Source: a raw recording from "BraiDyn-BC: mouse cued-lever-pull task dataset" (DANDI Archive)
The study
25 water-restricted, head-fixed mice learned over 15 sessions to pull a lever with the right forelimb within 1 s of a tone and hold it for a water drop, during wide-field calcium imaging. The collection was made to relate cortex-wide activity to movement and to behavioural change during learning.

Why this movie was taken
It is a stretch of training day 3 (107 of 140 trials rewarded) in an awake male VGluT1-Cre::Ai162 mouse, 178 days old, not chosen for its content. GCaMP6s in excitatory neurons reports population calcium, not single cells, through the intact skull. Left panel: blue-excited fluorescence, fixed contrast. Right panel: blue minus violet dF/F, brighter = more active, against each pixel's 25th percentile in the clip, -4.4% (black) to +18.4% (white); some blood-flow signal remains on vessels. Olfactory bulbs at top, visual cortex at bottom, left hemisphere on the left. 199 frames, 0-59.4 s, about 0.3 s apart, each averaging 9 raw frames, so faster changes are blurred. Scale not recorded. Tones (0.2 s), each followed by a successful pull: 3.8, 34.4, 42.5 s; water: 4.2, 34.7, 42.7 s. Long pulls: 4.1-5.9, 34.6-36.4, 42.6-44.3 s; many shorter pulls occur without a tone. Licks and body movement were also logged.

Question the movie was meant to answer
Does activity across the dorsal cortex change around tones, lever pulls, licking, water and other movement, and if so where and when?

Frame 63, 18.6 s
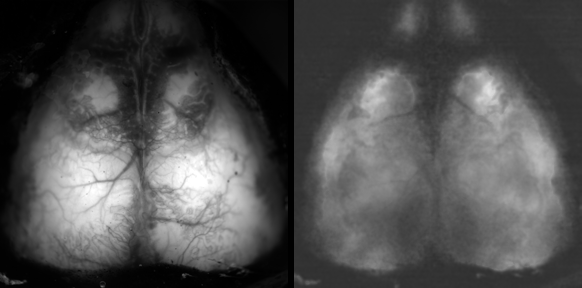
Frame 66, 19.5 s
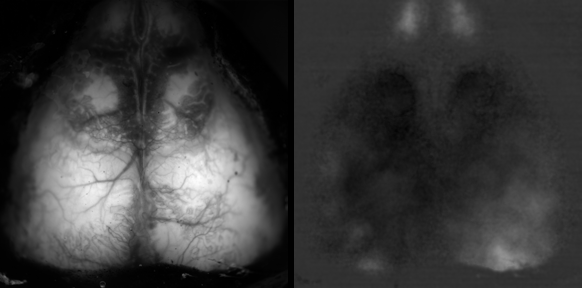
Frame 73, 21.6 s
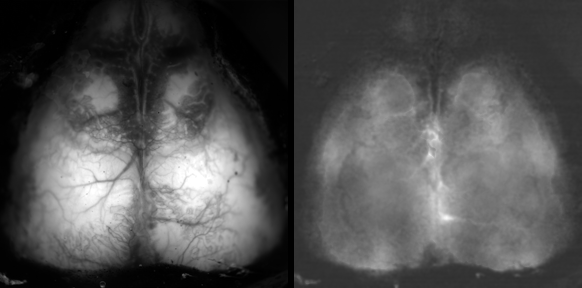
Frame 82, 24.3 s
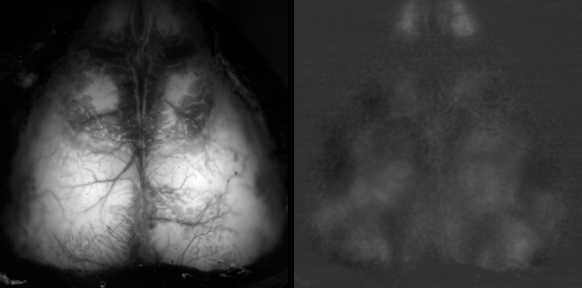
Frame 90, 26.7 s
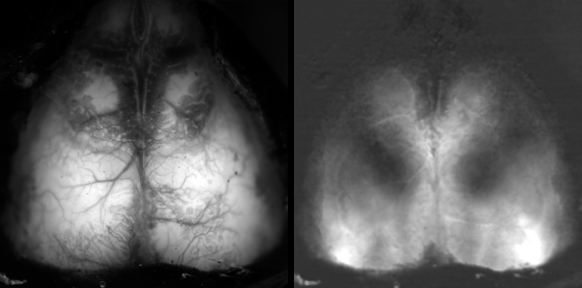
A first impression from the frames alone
A midline-visual network rises before some uncued pulls, then reverses sign with sensorimotor cortex. Frames: at 13.5 and 26.7 s a medial motor wedge, retrosplenial and visual cortex are bright while limb cortex is at the floor or weak; by 15.0 and 27.9 s the wedge is dark or near reference and limb and lateral cortex are bright. A related pattern with bright visual cortex, frontal patches and a low transverse band appears at 55.8 s. Established: mouse cortex has midline networks that can oppose lateral sensorimotor networks. Inference: an internal state may hand over to movement. Other pulls, such as those at 17.9 and 42.6 s, lack this lead-in, so initiation may have more than one route.

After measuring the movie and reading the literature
Midline-visual burst precedes some lever pulls
In six one-minute movies, 17 of 29 brief bursts in visual, retrosplenial and inner motor cortex were followed by a lever pull within about a second (about 8 expected by chance), but 12 were not, most pulls had no such burst, and its cause is untested.

The cause could not be tested: eye, face, forepaw and violet recordings are not in the movies. One average also speaks against a simple version of the claim: midline activity alone is not significantly raised before uncued pulls in any of five movies. What follows is about discrete bursts.

The bursts are real. At 13.2-13.5 s and 26.4-26.7 s visual cortex, retrosplenial cortex and a medial motor wedge brighten by about 3-13 % while limb cortex stays near baseline; about 1.2 s later the wedge is near reference and limb and lateral cortex are 5-10 % up. Blue light alone shows the rise. Two corrections: 26.7 s is already the pull-onset frame, so the lead-in is 26.4 s, and the limb 'floor' at 13.5 s is deepened by violet subtraction. Averaging and excerpting could not have made the map.

In six movies from four mice I found 29 bursts, with close copies in another mouse and in this mouse on day 9. Seventeen of 29 were followed by a pull within a second, against about eight at limb-matched times; thirteen of these were clearly uncued. Without the discovery movie it is 12 of 23. Single-movie tests are significant in only two of six, and pooled draws ignore clustering by mouse. Only 17 of 57 isolated pulls had a lead-in, which fits more than one route into a pull.

The handover idea is weaker. Midline and sensorimotor signals are positively correlated in every movie, limb late by up to one frame. Without a pull, limb cortex rose by a median of about 1 %, against 9 % with one, though 3 of 12 still rose 6-8 %. The reversal is mostly the movement's own later activity.

The bursts coincide with a whole-image shift of up to about 0.1-0.2 pixel, near equal inside and outside cortex in three movies. It reached 0.04 px at 26 of 29 bursts and is flat before 36 pulls without one. It is too small to create the signal. Its base rate was not measured, and over the main movie it tracks quiet limb cortex rather than midline activity. I infer, without proof, a small postural or alerting event that often opens a movement bout.

In the passages read, the source paper does not describe such a burst. The nearest opened work reports slow activity before self-initiated pulls and visual activation at locomotion onset. A 2026 preprint may overlap, but only its abstract was readable. New here is only the discrete burst in some pulls. I rate it a new case of a known kind.

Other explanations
1. Internal preparatory state handing over to movement (reader's view), about 0.2. For: pooled excess of pulls after bursts (17/29 v 8.2); pre-pull axis survives shift regression in 2 of 3 testable movies. Against: 12/29 have no pull, 40/57 isolated pulls lack a lead-in, limb usually stays flat when no pull follows. Face, pupil and forepaw traces unavailable.

2. Blink, saccade or other visual event, about 0.15. For: visual-dominated; V1 sometimes has a dark centre and bright surround (a check frame 47; a check frame 21). Against: a coincident whole-image shift is not expected from the eye alone (inference). Untested.

3. Limb signal decaying after the previous pull in still periods, lifting the axis, about 0.1. For: midline mean alone is not significantly raised before pulls (p=0.12-0.78). Against: discrete bursts are visible and exceed limb-matched chance.

4. Motion, blood or display artefact, about 0.05. Against: blue-only rise of 6-15 % in VIS and wedge against about 0.6-1.3 % rms predicted from shift, and little violet change in VIS. Bright sinus and vessels at pull onset are residual blood or motion signal.

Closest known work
Nearest opened by task: PMC9671502 (passages), Mitelut 2022, wide-field imaging before self-initiated lever pulls. Same: pre-movement cortical activity before uncued pulls. Differs: seconds-long slow oscillation or negative phase, limb and motor most informative, visual cortex least; no such burst in passages read. Left as new: a discrete burst in some pulls only, with an image shift.

Nearest opened by signal: PMC10592480 (passages), Shahsavarani 2023: transient visual activation at locomotion onset then limb activity; frontal variance falls more than 2 s before onset. Differs: locomotion, averages.

PMC12871110 (opened, passages), Shank3 preprint: motifs, including a parietal-retrosplenial one, correlate weakly with movement 1 s before forepaw movement; no reversal or head shift in passages read.

PMC10120783 (opened, passages): pre-start connectivity and M2 in spontaneous locomotion.

PMC13738511 and PMC13746218 (opened, only abstract-length text): resting rotational mode in mouse cortex-wide imaging whose phase at cue predicts a lever pull. Possibly overlapping; spatial pattern could not be checked.

PMC8385384 and PMC4458613: search hits only, not opened.

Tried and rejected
Steady opposition of the two networks: rejected; r is +0.60 to +0.91 in all six movies. Pure motion artefact: rejected by predicted size and blue-only traces. Pooled chance co-occurrence: rejected, but single-movie tests reach p<0.05 in only 2 of 6. Tone as the driver: 3 of 29 events had a tone within the next second, 2 within the previous 0.6 s. Midline mean rising before pulls on average: not supported in any of five movies. Projection or excerpting: the clips are 60 s excerpts not chosen for content; 9-frame averaging cannot create the map but makes a 0-1 frame lag barely resolvable; the 25th-percentile reference and violet subtraction deepen the limb low but do not create the blue-only burst. Not run: pupil, whisking, forepaw, true violet frames, base rate of small shifts, mouse-level statistics. Searches on eye movement and head posture found nothing closer.

